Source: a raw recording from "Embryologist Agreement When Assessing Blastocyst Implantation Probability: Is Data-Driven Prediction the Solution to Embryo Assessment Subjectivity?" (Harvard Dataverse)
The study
The deposit holds 143 time-lapse recordings, each of one human IVF embryo in a microwell. Its spreadsheets show that embryologists and a model graded these videos for implantation probability. There are no treatment or control groups.

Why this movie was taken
It is one recording of the many collected for grading, not chosen for what it shows, and may be uneventful. One living embryo lies in a round culture microwell of a time-lapse incubator (EmbryoScope-type, inferred from the image layout). Grey is label-free transmitted light at one focal plane, so structures out of that plane may be blurred or missed; the large ring is the wall of the well. There are 461 frames, about 15.0 min apart, from 0.6 to 115.7 h on the instrument's clock (zero not stated; inferred: insemination). Frame 100 = 25.4 h, 200 = 50.4 h, 300 = 75.4 h, 400 = 100.4 h. Pixel size, insemination method and culture conditions are unknown; no stimulus or treatment is recorded. The movie comes from a compressed MP4, shrunk to 360 px, with corner labels blanked, one fixed contrast and no registration. Abrupt whole-field changes of position, focus or brightness are probably from the instrument or dish handling.

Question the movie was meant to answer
How does this embryo's appearance change over the recording, when do any changes occur, and what visible features could an assessor use to grade it?

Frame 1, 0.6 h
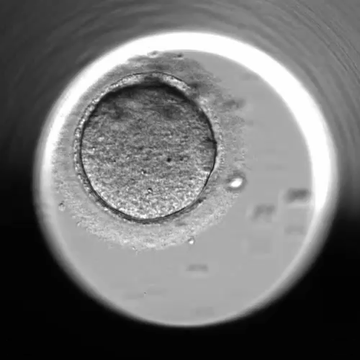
The system is one human egg at the start of IVF culture, still a single cell at 0.6 h. Its granular ooplasm carries the mitochondria, maternal mRNAs and proteins that run the first divisions, with the embryonic genome taking over mainly around the four- to eight-cell stage in other human embryos. The broad, grainy coat is probably the zona pellucida, the glycoprotein shell that normally admits sperm, blocks extra ones and later holds the blastomeres together. Between its inner edge and the oolemma lies a narrow, grainy perivitelline space, widest on one side, where a dark patch might be the first polar body, though it is not resolved.

No pronuclei or cleavage furrow are visible. If the clock starts at insemination, this is expected: a fertilized egg would still be completing meiosis II, and pronuclei usually appear several hours later. Fertilization therefore cannot be confirmed here. The smooth, round outline argues against overt degeneration, while the few dark inclusions have uncertain significance.

Over the next five days, without treatment, the recording can test whether this cell forms and loses pronuclei, cleaves evenly and on time, fragments, compacts and makes a blastocyst. Those are features assessors use to estimate implantation potential.

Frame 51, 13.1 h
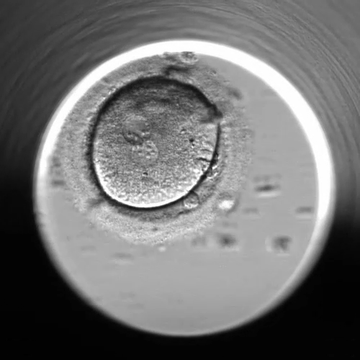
The egg has been fertilized and is now a zygote: two pronuclei lie side by side in the ooplasm at 13.1 h, somewhat off-centre, most simply one maternal and one paternal genome, though the image cannot show which is which. They are at most faint at 6.9 h, one is outlined by 7.9 h and both are clear by 8.9 h, then they become larger and lie close together. In other human zygotes, sperm-aster microtubules and dynein gather pronuclei like this while their DNA replicates. Several small nucleolar precursor bodies show in the sharper pronucleus; the other is partly out of focus.

Small round bodies appeared beside the oolemma by 2.6 h, with a second group by about 4.1-4.4 h. They are better polar-body candidates than the dark patch I suggested earlier, although some may be fragments. The ooplasm also drew in slightly over the first hours. By 13.1 h the cell has probably turned, as these bodies shifted around it, and its surface is notched nearby; this could be cortical contraction, but is not cleavage. Assessors would note two pronuclei and normal timing.

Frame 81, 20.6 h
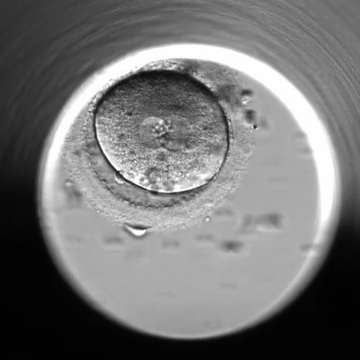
The zygote is preparing to bring its two parental genomes together, but it has not yet entered first mitosis. Its pronuclei swell through about 18-19 h, probably by nuclear import as DNA replication proceeds, and settle nearer the middle of the cell.

Their nucleolar precursor bodies gather at the shared interface, already biased that way in one pronucleus at 14.4 h and tightly clustered in both by 16.9 h. In other human zygotes, dynein and centrosome-organised microtubules draw these bodies and the associated chromatin toward the contact, helping the first spindle capture both genomes; the chromatin itself is unseen here.

The surface notch smooths out by 20.6 h without dividing the cell, consistent with transient cortical contraction, although rolling of the embryo could partly hide it. Both pronuclear outlines persist, so envelope breakdown is still ahead. Assessors would favour the matched, touching pronuclei and aligned precursor bodies.

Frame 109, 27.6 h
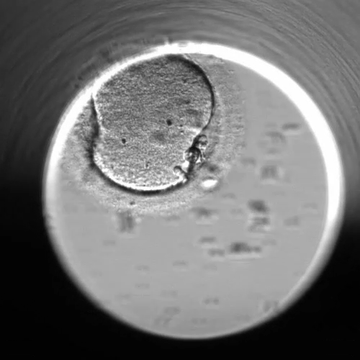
The zygote has entered its first mitosis and is now starting to divide in two. Both pronuclei, with clustered precursor bodies, are still outlined at 25.1 h but are gone by 25.4 h, leaving only a faint patch, so their envelopes broke down in that short interval. In other cells, CDK1-cyclin B drives this breakdown, freeing both genomes for spindle capture; the spindle and chromosomes are unseen here.

At 25.4-26.4 h the cell is rounder and its ooplasm more evenly granular, consistent with mitotic rounding and organelle redistribution. By 27.6 h opposite sides pinch inward, probably through an actomyosin ring positioned by the anaphase spindle. Unlike the earlier one-sided notch, this is a true cleavage furrow, but no membrane yet visibly separates the two similar-sized lobes.

Small bodies cluster by one end of the furrow. Some were already there and may be polar bodies; others may be new fragments or blebs. Assessors would note the near-even division and the timing: roughly 2-2.5 h from breakdown to furrowing, close to the 165-minute median in labelled human zygotes (PMC9643329).

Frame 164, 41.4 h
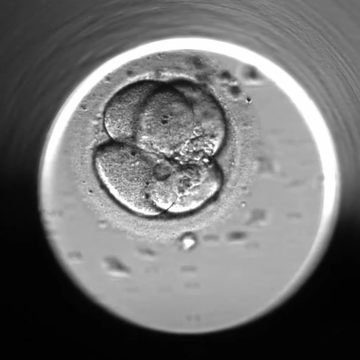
The embryo has completed two rounds of cleavage, dividing the egg's stored cytoplasm into four blastomeres without obvious growth. The first furrow closes quickly, giving two similar-sized cells by 27.9 h. Both stay undivided through 38.4 h, about 10.5 h in which they probably replicated DNA before mitosis; this argues against a rapid, direct cleavage to three cells.

The two cells then divide almost together. One is furrowing at 38.6 h and has split by 38.9 h, giving three cells; its sister follows by 39.4 h, giving four, so the lag is well under an hour and their cell cycles are closely matched. The new cells settle into place by 41.4 h. Overlapping outlines place the blastomeres at different depths, perhaps in a tetrahedral arrangement.

Small, pebbly bodies beside the furrow become more extensive by 29.9 h and persist among the cells. Many are probably cytoplasmic fragments pinched off during cytokinesis, though polar bodies may be among them. Assessors would favour the timing, near-synchrony and fairly even cells, but mark down the fragmentation, whose volume cannot be judged from one plane.

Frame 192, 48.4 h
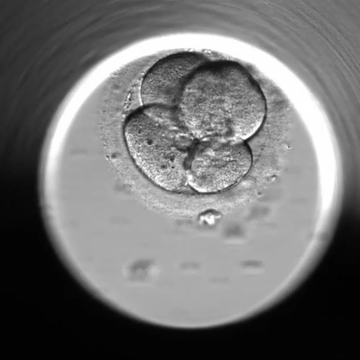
The embryo holds at four blastomeres through 48.4 h, with no furrow in any cell, so each has probably spent most of the 9 h since the four cells formed in the interphase of its third cycle. The cells are likely replicating DNA, and in other human embryos transcription from the embryo's own genome builds up around this stage. Nuclei are not resolved, so this rests on the stable cell count.

The blastomeres do change places in view: the two that overlapped heavily at 41.4 h overlap less by 44.9 h, and by 46.1 h the group has turned. Whole-embryo rolling, perhaps with some cell shifting, explains this best. The boundaries stay deeply indented, so the cells are not yet compacting.

The pebbly fragments look less extensive between the cells, while others show in the perivitelline space beside the uppermost cell. Rotation and focus could account for this, so reabsorption is unproven. Assessors would note the four-cell pause, some fragmentation and unequal profiles, which may partly reflect depth.

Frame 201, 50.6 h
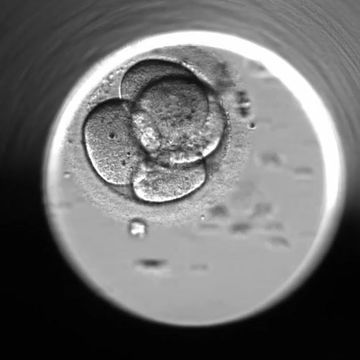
The embryo most likely stays at four cells through 50.6 h, extending the four-cell interval to about 11 h while it rolls as a whole, faster after 49.6 h. The blastomere with dark inclusions keeps them as landmarks, and material clinging outside the zona travels around with the cells, so this is mainly rotation of the whole embryo rather than blastomeres migrating past one another. What drives the roll is not visible.

The curved line that appears within the largest profile from about 49.6-49.9 h could suggest a new division. It is better explained as the far edge of the blastomere behind it: the line shifts steadily across, the doubled region darkens, and no furrow forms. A fifth cell cannot be fully excluded in one plane.

Pebbly fragments show again among the cells, including a bright oval group, which weakens the idea of reabsorption. Contacts remain indented, so compaction has not begun. Assessors would delay judging cell evenness in this overlapping view.

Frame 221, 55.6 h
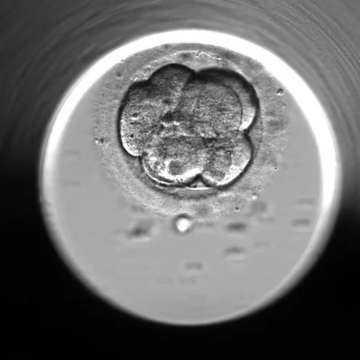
The embryo has entered its third cleavage round, ending the four-cell pause and subdividing the same cytoplasm into smaller blastomeres. At 51.4 h it still reads most simply as four cells. A boundary beside the inclusion-bearing cell at 52.4 h could be the first new division or an overlap. By 53.1 h several surfaces are lobed and irregular, probably as cortical actomyosin reshapes dividing cells, and smaller domed cells are separated by clefts at 53.9-54.9 h. The divisions therefore cluster within about 4 h, though rolling and shifting of the embryo prevent tracing every daughter.

At 55.6 h at least six profiles are distinguishable; overlap leaves seven or eight possible. The outline changes little after 54.9 h, suggesting the burst is slowing. Smooth rounded patches in the lower cells may be re-formed nuclei, but could be fragments or overlap.

The cells pack more closely, yet notches persist, so this is not clear compaction. Assessors would favour the timing and clustered divisions, while noting persistent fragments and uncertain evenness.

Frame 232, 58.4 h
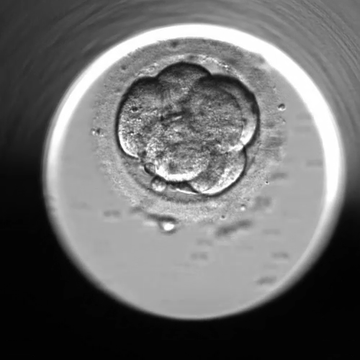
The embryo pauses after its third cleavage burst: no new furrow appears from 55.6 to 58.4 h, and I still count at least six blastomeres, with seven or eight possible. This supports the earlier suggestion that the burst was ending. Most cells are probably in interphase, replicating DNA and transcribing more from the embryonic genome. The smooth patches in the lower cells stay in place through about 57.4 h, which favours nuclei over chance overlap, but they fade as internal boundaries blur, so they remain unproven.

The whole embryo turns slowly, with material on the zona moving the same way as the cells. Beside the lower cells, thin curved membranes give way to distinct round bodies in the perivitelline space by 57.1 h. These are probably existing fragments rounding up or turning into focus, since no cell is seen pinching them off.

Clefts remain deep, so E-cadherin-based compaction, known from other embryos, is not yet evident. Assessors would note the stable count and persistent fragments.

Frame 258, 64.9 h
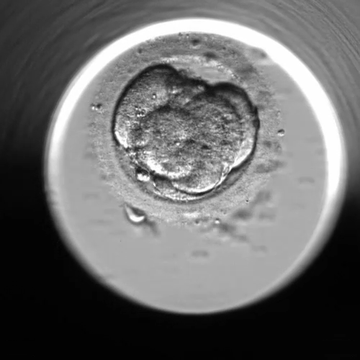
The embryo appears to remain in the long interphase after its third cleavage, about 10 h since that burst slowed, with no clear new furrow by 64.9 h. Blastomeres are probably replicating DNA and expanding transcription from the embryonic genome. Overlap still prevents an exact count, so a division deeper in the cluster could be missed.

The cluster also rearranges. Its inclusion-bearing cell, the fragments and material on the zona turn slowly the same way, indicating whole-embryo rotation. The domed uppermost cell additionally flattens in profile from about 61.7 h and is replaced by a recessed, rough-edged gap by 63.9-64.9 h. It most likely tilts or slides out of the focal plane, perhaps exposing fragments between neighbours; shrinkage or lysis is not shown.

Some clefts look shallower around 60.7-62.7 h, but others reopen afterwards, and individual outlines persist. Stronger adhesion is possible, but sustained compaction is not established. Assessors would note the pause, the persistent fragments and the uneven profiles.

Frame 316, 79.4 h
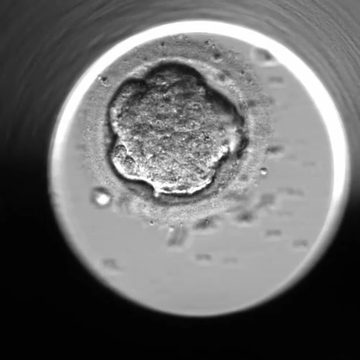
The embryo passes from separate blastomeres to a compacting morula, after a fourth cleavage round that probably begins near 67 h. New clefts and smaller profiles appear beside the inclusion-bearing cell by 66.9-67.9 h, while a large cell at the margin still looks undivided at 69.7 h; small profiles pack the whole cluster by 71-72 h. The divisions are therefore spread over several hours, although rolling hides individual furrows and prevents an exact count.

Compaction follows: deep clefts shallow by 72.2-74.7 h, and most internal boundaries are lost by 76.9 h as the mass draws away from parts of the zona. In other human embryos, actomyosin contractility drives this while E-cadherin holds cells together, and outer cells polarize, preparing for trophectoderm.

A domed cell already bulges out again by 77.4 h, and at 79.4 h the outline is lobed while the interior stays blended. Outer cells may be rounding for mitosis or partly relaxing; full decompaction is not shown. Small round bodies at the margin may be fragments left out of the morula.

A domed upper cell is back by 65.4 h, supporting the earlier tilting explanation over lysis. Assessors would favour compaction on day four, but note the uneven margin and possible excluded material.

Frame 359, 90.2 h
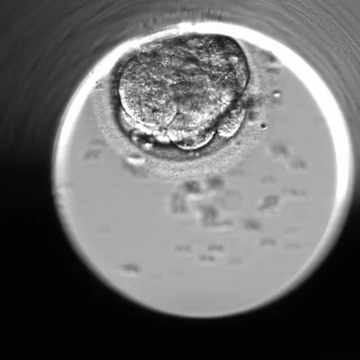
The morula first loosens further at its surface, then tightens again. From 79.9 to about 83.4 h several outer cells dome out strongly while the interior stays blended, so the relaxation or rounding seen at 79.4 h peaks here; one clear dome at 81.2 h can be followed as a marginal cell until at least 83.4 h. The lobes are largely smoothed by 84.7-86.7 h, which favours temporary rounding or relaxation of outer cells over lasting decompaction. Cortical actomyosin and E-cadherin contacts probably flatten cells against each other again, while polarized outer cells may be sealing tight junctions, neither of which is visible here.

Compaction is incomplete: a small rounded body sits outside the main mass at 88.4 h, and by 90.2 h two domed profiles bulge from its lower margin. They could be excluded blastomeres, large fragments, or cells rounding for division; rotation may also have exposed them.

Pale crescents beside the mass at 84.7 and 88.4-90.2 h might be the first fluid pockets, but thin cells out of focus explain them equally well, and no stable, enlarging cavity shows. Assessors would note a compact but uneven morula, with blastocyst formation unconfirmed.

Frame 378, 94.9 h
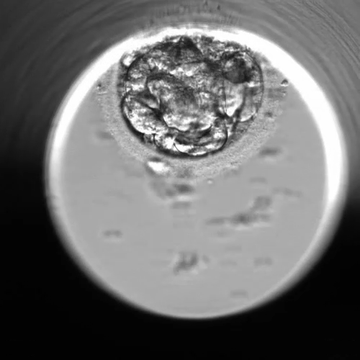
The morula is reorganizing and probably starting to cavitate, becoming an early blastocyst. Its blended interior breaks into curved boundaries from 90.9 h, and by 92.7 h a granular central mass stands apart from paler, domed peripheral cells. These cells spread against the zona, filling most of the lower perivitelline gap by 94.9 h, when clearer spaces lie between centre and rim.

In mouse embryos, outer cells seal tight junctions while Na⁺/K⁺-ATPase and aquaporins move salt and water inward, opening small pockets that merge into a blastocoel. That fits here, but vacuoles, partial decompaction or rotation could look similar, and no single enlarging cavity is established. The central mass is not yet identifiable as inner cell mass.

The pale cell on one side persists and broadens, which weakens the transient mitotic-rounding explanation for that bulge. A dark, rounded body beside it from 94.2 h may be a dense excluded cell or fragments. Assessors would note possible early cavitation but irregular organization.

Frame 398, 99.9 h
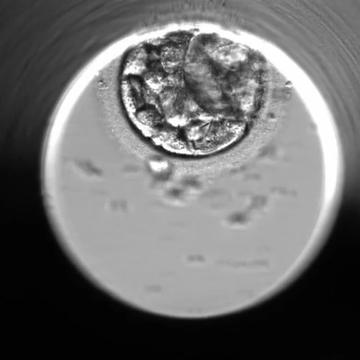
The embryo is now probably an early blastocyst, with one fluid-filled domain becoming dominant. A small, smooth-walled pocket beneath the central mass, distinct by 95.9-96.7 h, shrinks through 98.2 h and is gone by 99.2 h. Meanwhile the dark rounded body seen earlier enlarges and pales through 97.4 h, and a curved boundary sharpens where it lay from 98.2 h, enclosing a broad, smoother domain by 99.2-99.9 h. The body may therefore have been a swelling fluid pocket that merged into this domain instead of a dense excluded cell. In mouse embryos, ion-driven water entry opens many pockets, and small ones empty into larger ones. That fits here, but a change of focus could also hide the small pocket, and a large out-of-focus cell could mimic part of the cavity.

The outer cells press into the remaining marginal notch, which shrinks after 98.2 h but is still present at 99.9 h. This favours cavitation over the partial decompaction I considered. The zona has not clearly thinned, so full expansion is still ahead.

Assessors would note probable blastocyst formation around 99 h, but could not yet grade inner cell mass or trophectoderm reliably.

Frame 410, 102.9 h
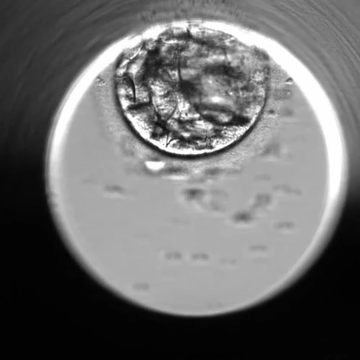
The early blastocyst is probably still taking in fluid and pressing its outer cells outward. Between 99.9 and 102.9 h its diameter grows by about 8%, roughly a quarter more volume if it is near spherical, and its margin becomes a nearly continuous curve against the zona. A small indentation beside the lower cells persists through 101.9 h and is gone by 102.2-102.4 h.

Thin, stretched boundaries appear along one side by 102.4 h, consistent with outer cells flattening into trophectoderm as fluid pressure rises. Small rounded clear bodies appear among the lower cells at 101.4-101.9 h, then lose definition. They may be pockets merging or emptying, but vacuoles or a focus change fit too.

The broad domain keeps its lower curved edge but blurs above and does not clearly enlarge, so one dominant cavity remains probable, not proven. The zona may be thinning slightly. Assessors would note early expansion, with no distinct inner cell mass to grade.

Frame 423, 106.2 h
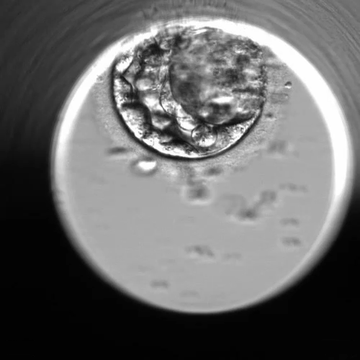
The embryo is separating into a large rounded domain and a rim of spread cells, strengthening the case for cavitation. The domain's inner edge becomes a continuous curve by 104.7 h and stays, bordered by a thin band of cells. Opposite it, rim cells flatten against the zona, and clear, concave spaces between them and the band shift in shape through 106.2 h. These spaces are probably fluid, opened by ion-driven water entry.

I earlier took the broad domain as the dominant cavity, but its mottled, granular interior now makes this less secure: it could be a cavity overlain by out-of-focus trophectoderm, or a bulky cell mass beside the fluid.

A granular sphere from 103.4 h persists near the lower rim, so it is unlikely to be a pocket that quickly emptied; a loose cell, fragment or vacuole fits better.

The outer diameter grows by about 5% to 104.4-104.9 h, then drops by about 4% within one interval and stays there to 106.2 h. Fluid entry was therefore probably interrupted by a brief, minor leak, although tilting could contribute, and no net expansion results. Assessors would note cavitation, irregular rim cells and an inner cell mass still not distinguishable.

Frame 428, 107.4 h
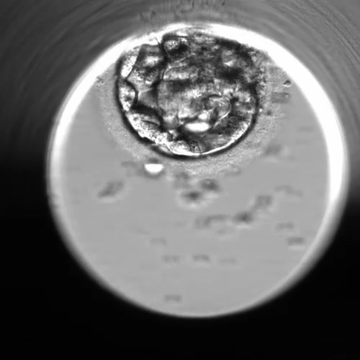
The early blastocyst has probably contracted, abruptly losing fluid as its main domain caves in. The broad domain keeps its smooth, taut edge through 106.7 h, breaks into folded, granular profiles by 106.9 h, and is replaced by an irregular cell mass by 107.2 h. The embryo also shrinks by somewhat under a tenth in width, its margins drawing in, which implies roughly a fifth less volume. That is a partial collapse, well short of the 50% loss most clinical studies require (PMC10546075). The rim cells on the far side keep their arrangement, arguing against rolling or refocusing.

This speed fits leakage better than cell movement: in other blastocysts, cavity pressure and cortical tension can open trophectoderm junctions, sometimes near dividing cells, and the wall then falls inward. The leak itself is unseen, and the cause of spontaneous collapse in human embryos remains unclear (PMC10546075).

The change makes a fluid cavity under out-of-focus trophectoderm likelier than the bulky cell mass I considered at 106.2 h, though rupture of a large vacuole remains possible. Some clear spaces beside the rim persist, so fluid loss is incomplete. Assessors would note the contraction and watch for re-expansion before grading.

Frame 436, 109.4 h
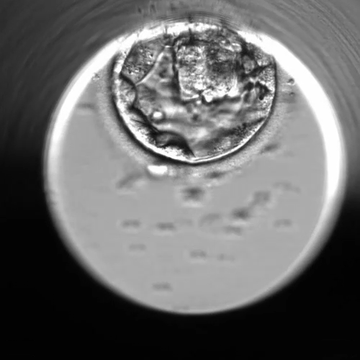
The blastocyst is refilling after its contraction, a recovery that requires its outer epithelium to hold fluid again. From 107.7 h it widens steadily, by about an eighth by 109.4 h, exceeding its width before the contraction by about 5%. The rim cells spread thinner and the grainy zona narrows as they press outward. Resealed tight junctions and Na⁺/K⁺-ATPase-driven water entry, known from mouse blastocysts, would explain this.

The clear spaces beside the rim join into one broad cavity by 108.7 h, while the cell mass draws together against one wall. A thin strand spanning the gap at 108.2-108.4 h is then lost, but other bridges to the rim remain. This cohesive, multicellular mass is now a good inner cell mass candidate, though its identity is unlabelled. Because it lies where the broad domain was, that domain may have been partly cell mass after all, and the contraction may have merged compartments.

Assessors could now grade rapid re-expansion, a compact candidate inner cell mass, and irregular trophectoderm.

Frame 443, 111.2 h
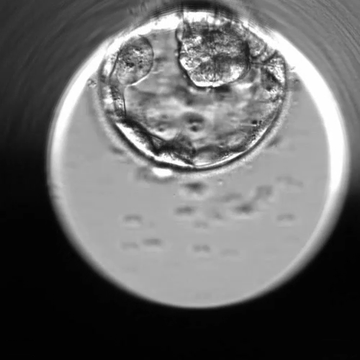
The blastocyst is expanding while its inner cells tighten into a discrete ball, so the outer epithelium is now holding fluid well. From 109.4 to 111.2 h the embryo widens steadily by about a ninth, probably through continued ion-driven water entry. The zona narrows further, and bulging rim cells along one side flatten into a thin sheet as the wall stretches.

The candidate inner cell mass changes from a squared, ragged block to a rounded, sharply bounded cluster by 110.7 h, consistent with strong cell adhesion and surface contractility. A small rounded protrusion on its side at 110.2-110.7 h is largely gone by 110.9 h; it may be a bleb or the remnant of a tether that recoiled. Tethers on the opposite side persist.

A large granular cell on the wall rounds into an oval bulge instead of flattening. It could be entering mitosis or poorly integrated, but no division shows. Assessors would favour expansion and the compact inner mass, and mark down the sparse, uneven trophectoderm.

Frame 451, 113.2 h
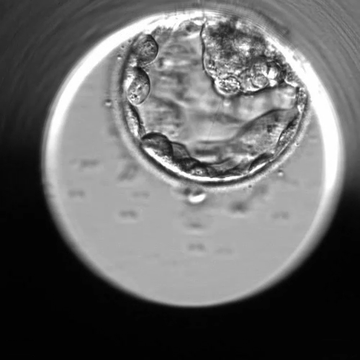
The blastocyst pauses its expansion while cells in its wall divide and its inner cluster spreads. The large granular wall cell I flagged at 111.2 h becomes two adjoining rounded cells by 111.4 h, and both persist to 113.2 h. This most likely completes the mitosis I suspected, weakening poor integration as the reason for its rounding, though turning could separate two overlapping cells.

The embryo's width stays nearly constant, so fluid entry and leakage are probably close to balanced. The opposite wall thickens into arched, inward-bulging profiles from 112.4 h, suggesting lower wall tension, but an oblique view after slight rotation fits too. No collapse shows.

The candidate inner cell mass gains a cleft by 111.9-112.2 h, then broadens along the wall, largely closing the tethered gap by 112.9 h. Rounded cells stand out at its edge by 113.2 h, perhaps from division or looser packing. Assessors would note a large cavity, a sizeable but less smooth inner mass, and uneven trophectoderm.

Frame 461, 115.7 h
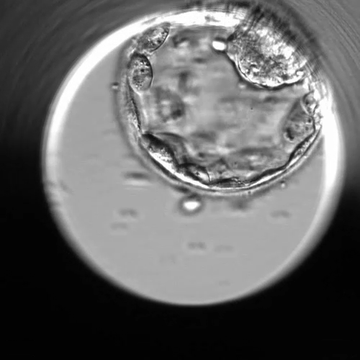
The blastocyst resumes slow expansion and its inner cluster tightens again, ending the recording as a cavitated embryo still inside its zona. Between 113.2 and 114.4 h the cavity broadens and the visible wall moves outward by about 4%, roughly half the rate of the earlier refilling, with no clear gain afterwards; fluid entry probably only slightly exceeds leakage.

The candidate inner cell mass loses its protruding edge cells by 114.4 h and becomes a smooth, narrower dome by 114.9 h, probably through adhesion and surface contraction. Tilting and the overlapping well wall may exaggerate its narrowing. A bright body beside it from 114.9 h is unidentified.

The broad arched profile on the wall resolves into separate rounded cells by 113.7-113.9 h, favouring my oblique-view explanation over slackening. The two presumed daughters stay distinct and rounded, so they have not fully flattened into epithelium.

Assessors would favour the large cavity and cohesive inner mass, but mark down the sparse, uneven trophectoderm; no hatching shows, and implantation cannot be judged here.

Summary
A fertilized egg divides stored cytoplasm into smaller cells, which then adhere, form an epithelium and pump fluid. Two pronuclei are clear by 8.9 h. Their precursor bodies align at the shared interface by 16.9 h, and their envelopes break down between 25.1 and 25.4 h. A furrow at 27.6 h gives two cells by 27.9 h. These divide almost together, giving three cells at 38.9 h and four by 39.4 h, followed by a pause of about 12-13 h and clustered third-round divisions around 52-55 h, to at least six cells. A fourth round probably runs from about 67 to 72 h.

Compaction, probably driven by actomyosin and held by E-cadherin, blends the cells by 76.9 h. Outer cells bulge again from 77.4 h, most strongly at about 80-83 h, then the outline smooths by 84.7-86.7 h. Cavitation is probable from 92.7-99.9 h. The embryo contracts abruptly around 107 h, losing roughly a fifth of its volume as its main domain caves in, and refills from 107.7 h, presumably through resealed junctions and ion-driven water entry. It ends at 115.7 h as an expanded blastocyst with a cohesive candidate inner cell mass, a sparse wall and a thinned zona.

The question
The movie answers this partly. It clearly dates the major changes: pronuclei (8.9-25.1 h), first cleavage (27.6-27.9 h), four cells (39.4 to about 52 h), compaction (72.2-76.9 h, with later lobing), contraction (106.9-107.2 h) and expansion (107.7-115.7 h). Times after insemination depend on the inferred clock zero.

An assessor could favour the two pronuclei, orderly and near-synchronous early divisions, day-four compaction, re-expansion and cohesive inner mass. Fragmentation, possible excluded cells and the sparse, uneven trophectoderm would lower the grade. Spontaneous collapse is linked to fewer euploid embryos and pregnancies (PMC10546075), but this contraction falls short of the 50% loss most studies require. The exact cell count after about 52 h, fragment volume and the start of cavitation remain uncertain in one plane. Ploidy and implantation are not shown, so the grade's predictive value cannot be tested.

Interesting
1. The contraction was followed by a simpler architecture: several clear spaces joined into one cavity by 108.7 h, and the inner cells rounded into a cluster by 110.7 h. Fluid loss may help break tethers and merge compartments. I am fairly confident of the sequence, but not of cause. Multi-plane imaging with a junction label and a fluid tracer, or controlled puncture in mouse blastocysts, could test it.

2. The morula blended by 76.9 h, lobed from 77.4 h to about 83 h, then tightened. Synchronous mitotic rounding or a temporary drop in contractility could explain this. The shape change is likely real, the mechanism uncertain. Imaging chromatin and myosin in consented research embryos would separate them.

3. One wall cell became two adjoining rounded cells by 111.4 h, and similar cells still bulge into the cavity at 115.7 h. They may be slow to re-enter the epithelium, perhaps through weak polarity or abnormal division. Division is probable, poor integration a guess. Tracking labelled nuclei, staining CDX2 and ZO-1, and single-cell ploidy testing could distinguish these.

